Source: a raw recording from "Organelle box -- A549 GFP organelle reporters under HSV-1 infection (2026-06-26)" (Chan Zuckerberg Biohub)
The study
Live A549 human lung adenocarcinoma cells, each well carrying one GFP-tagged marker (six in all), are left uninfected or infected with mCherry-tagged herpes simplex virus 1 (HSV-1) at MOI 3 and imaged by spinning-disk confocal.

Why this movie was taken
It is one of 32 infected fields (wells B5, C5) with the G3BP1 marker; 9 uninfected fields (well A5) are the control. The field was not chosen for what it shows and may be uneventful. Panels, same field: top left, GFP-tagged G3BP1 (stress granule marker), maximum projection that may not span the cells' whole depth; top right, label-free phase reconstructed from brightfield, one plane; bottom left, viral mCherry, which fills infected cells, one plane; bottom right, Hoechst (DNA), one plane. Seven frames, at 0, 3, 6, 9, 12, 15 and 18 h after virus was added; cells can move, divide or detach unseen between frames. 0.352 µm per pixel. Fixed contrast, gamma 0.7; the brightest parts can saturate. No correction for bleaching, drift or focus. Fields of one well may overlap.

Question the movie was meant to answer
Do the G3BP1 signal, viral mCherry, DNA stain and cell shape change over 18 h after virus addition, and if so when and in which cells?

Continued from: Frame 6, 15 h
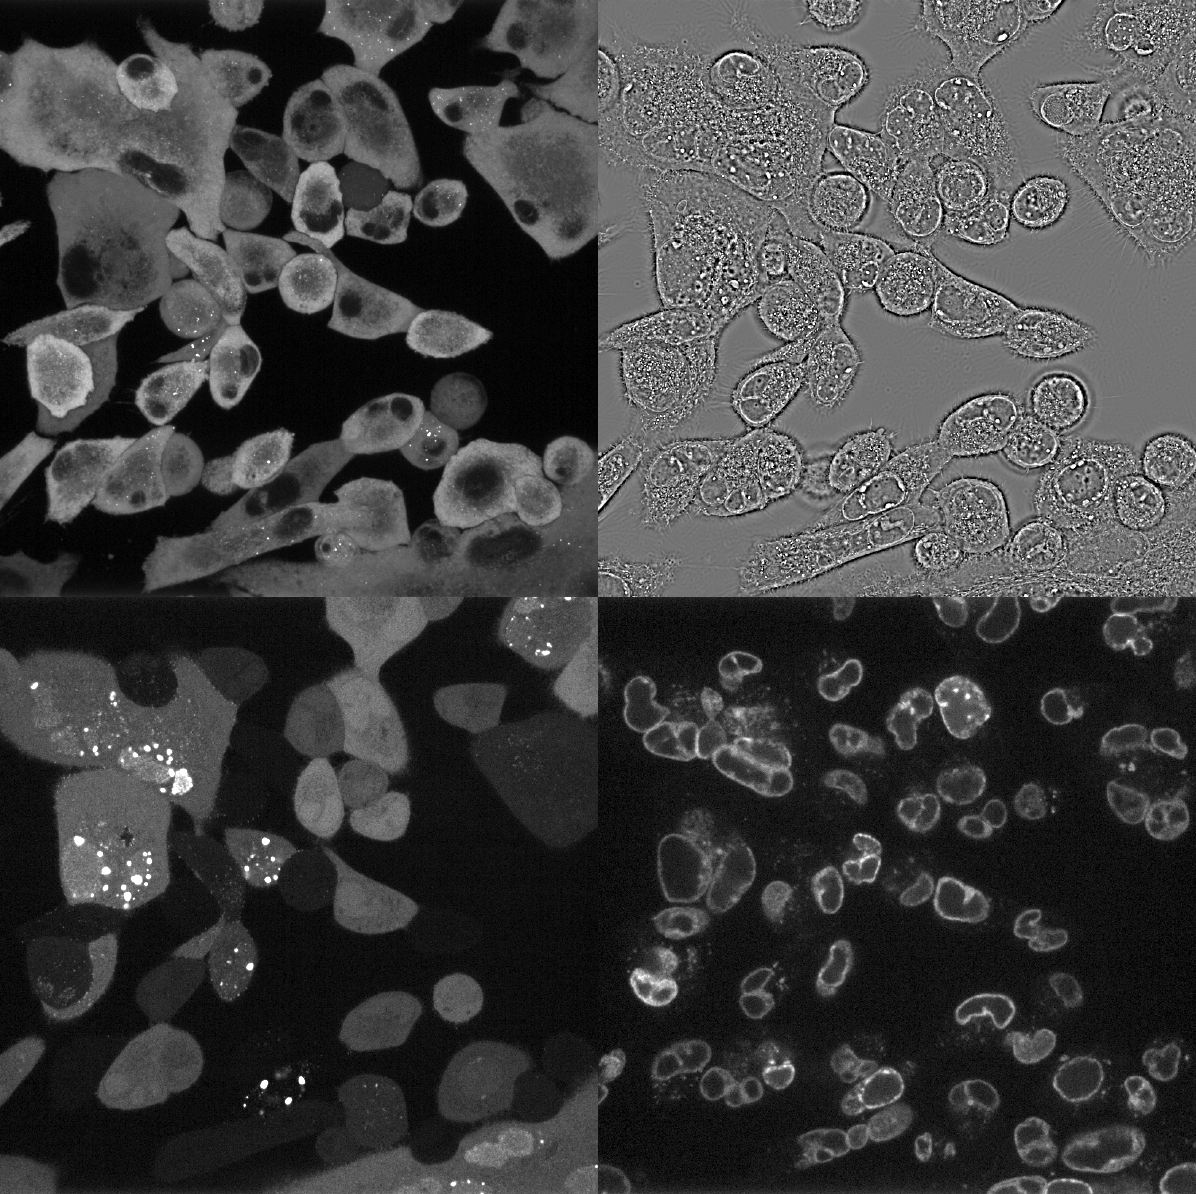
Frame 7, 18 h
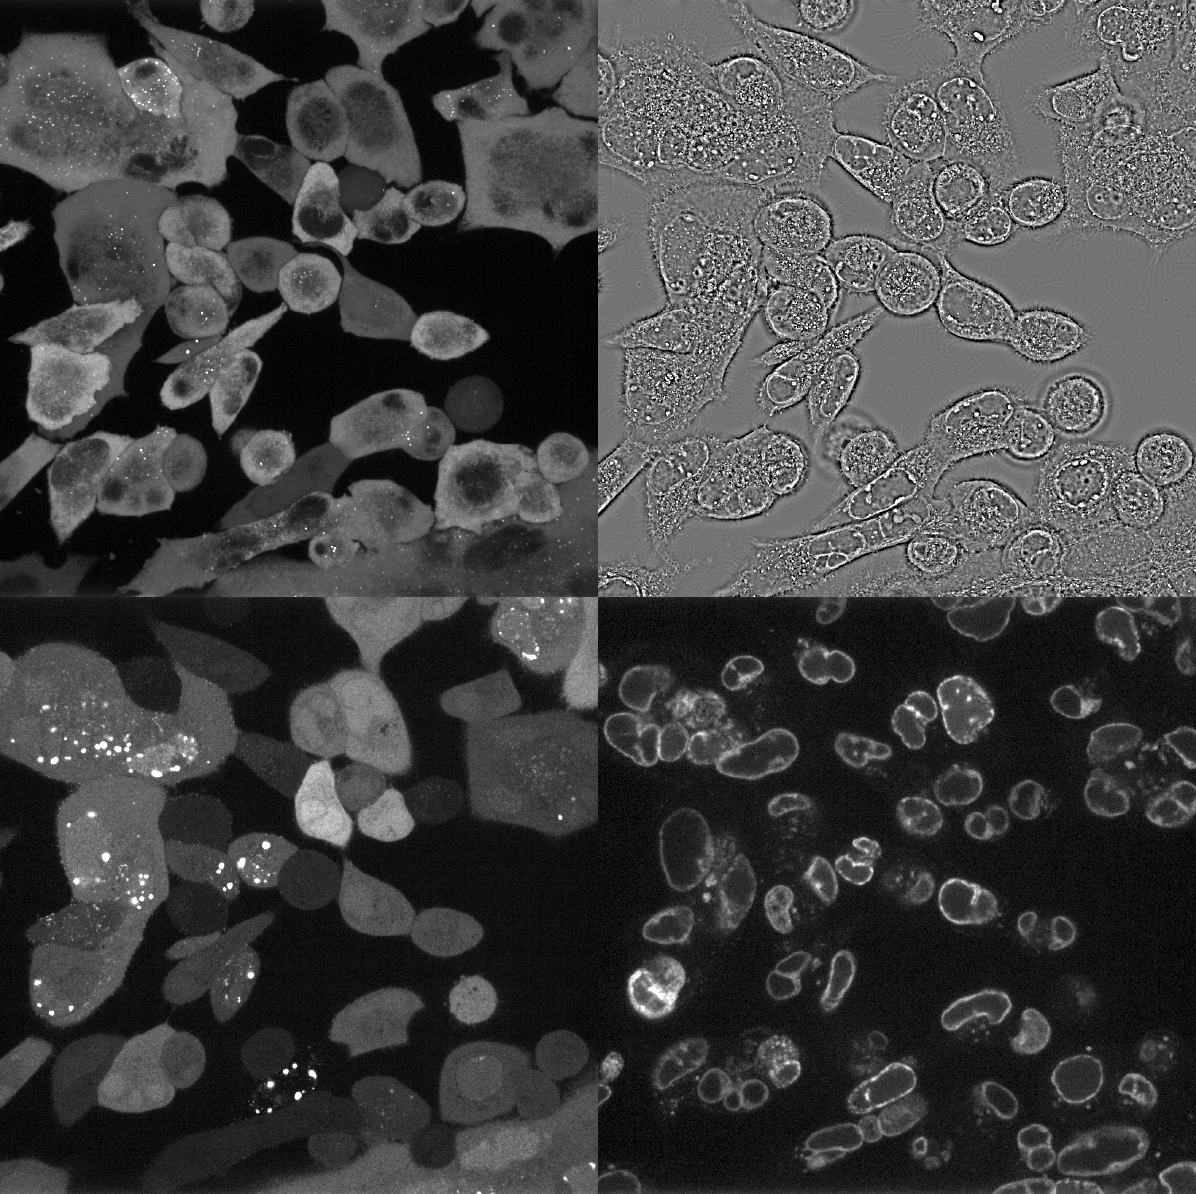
Viral gene expression keeps rising and now marks nearly every cell, although many remain dim. mCherry becomes clear in the tapered cell at the bare area and is strongest in two compact cells near the field's centre. Hollow, rimmed nuclei remain widespread, fitting continued viral replication, and most cells stay attached without obvious mass lysis.

G3BP1 condensation rises sharply again, with at least as many specks as at 9 h, so the decline I described at 12 and 15 h has reversed. The rounded cell indenting the merged multinucleate mass fills with small granules while its mCherry stays low, as expected if weak viral expression leaves stress granule assembly unblocked. But many fine specks also appear in strongly positive cells, most densely in that merged mass and also in the giant cell, which breaks the inverse relationship. These could be late translational stress, RNase L-dependent bodies or other non-canonical G3BP1 aggregates; they mostly do not coincide with the bright mCherry dots.

The broad expresser and the broad cell below it still share a neck, with near-equal mCherry and no clear boundary across it, perhaps through fusion, though overlap remains possible. Some cells still elongate, so motility persists.

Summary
HSV-1 expresses its genes and replicates in A549 nuclei, while infected cells can halt translation and condense G3BP1 with stranded mRNAs into stress granules. At 0 and 3 h G3BP1 was diffuse apart from a few perinuclear specks, also present in uninfected cells, and no cell showed mCherry. Contraction began by 3 h and was widespread by 6–9 h, ahead of most visible mCherry. At 6 h a subset of cells formed scattered granules, while mCherry was just detectable in two others. By 9 h granules were more numerous, mainly in cells without clear mCherry, and strong expressers stayed mostly diffuse. Hollow, rimmed nuclei also became common, probably because replication compartments displaced chromatin, as known for HSV-1 (PMC5378911). Granules became fewer at 12–15 h as mCherry spread to most cells, and two multinucleate neighbours appeared to merge. Specks then rose again by 18 h, many in strong expressers. Viral antagonism of PKR signalling or granule assembly could explain the early inverse pattern, but the movie does not test it. Most remaining cells stayed attached, amid wide bare areas.

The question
Yes: all four readouts change. Shape changes from 3 h. mCherry starts in single cells at 6 h and covers about 28, 60, 83 and 93% of cell area at 9, 12, 15 and 18 h. Hollow nuclei are about a quarter of those measurable at 9 h, over half at 12 h and most by 18 h. G3BP1 granules appear in a minority of cells from 6 h, peak first at 9 h, fall, and return at 18 h with at least as many specks. The early granules favour cells without mCherry; the late ones do not. Diffuse G3BP1 also dims: its brighter regions lose nearly half their intensity. The uninfected fields checked stay flat, spread, divide in some cells, keep solid nuclei, show no comparable granule waves and lose little G3BP1 brightness, so bleaching does not explain the dimming, and contraction, granules and hollowing go with infection. Lower protein synthesis, virus-induced shutoff or loss of bright cells could cause the dimming. Other infected fields of wells B5 and C5 follow the same course, with smaller late granule rises. The limits are one uninfected well, sparser at the start, and three-hour gaps that make tracing individual cells unreliable.

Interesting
1. Bright mCherry dots persist from 9 to 18 h in some cells, often over or around nuclei. At 12–18 h one cell has dots around a hollow nucleus with almost no diffuse signal. They could be viral protein assemblies, reporter aggregates or lysosomal mCherry. Their presence is certain, their identity is not. Test with z-stacks, capsid and ICP8 staining, and LAMP1.

2. Nuclear hollowing appears to precede bright mCherry: at 9 h a rounded cell near the lower right has a rimmed nucleus with barely detectable reporter, and is clearly positive by 12 h. Replication may outrun reporter accumulation, making mCherry a late readout. Confidence is moderate. Test with ICP4 or ICP8 staining, faster imaging and a polymerase inhibitor.

3. G3BP1 condensation comes in two waves, first in mCherry-negative cells and then, at 18 h, also in strong expressers such as the merged mass and the giant cell. The late specks may be true granules escaping viral control, RNase L-dependent bodies, which form in A549 cells independently of PKR (PMC7008361), or other aggregates. The second wave is clear in this field; its identity is low confidence. Test with eIF3, PABPC1 and poly(A) RNA co-staining, cycloheximide, and PKR-null and RNase L-null cells.

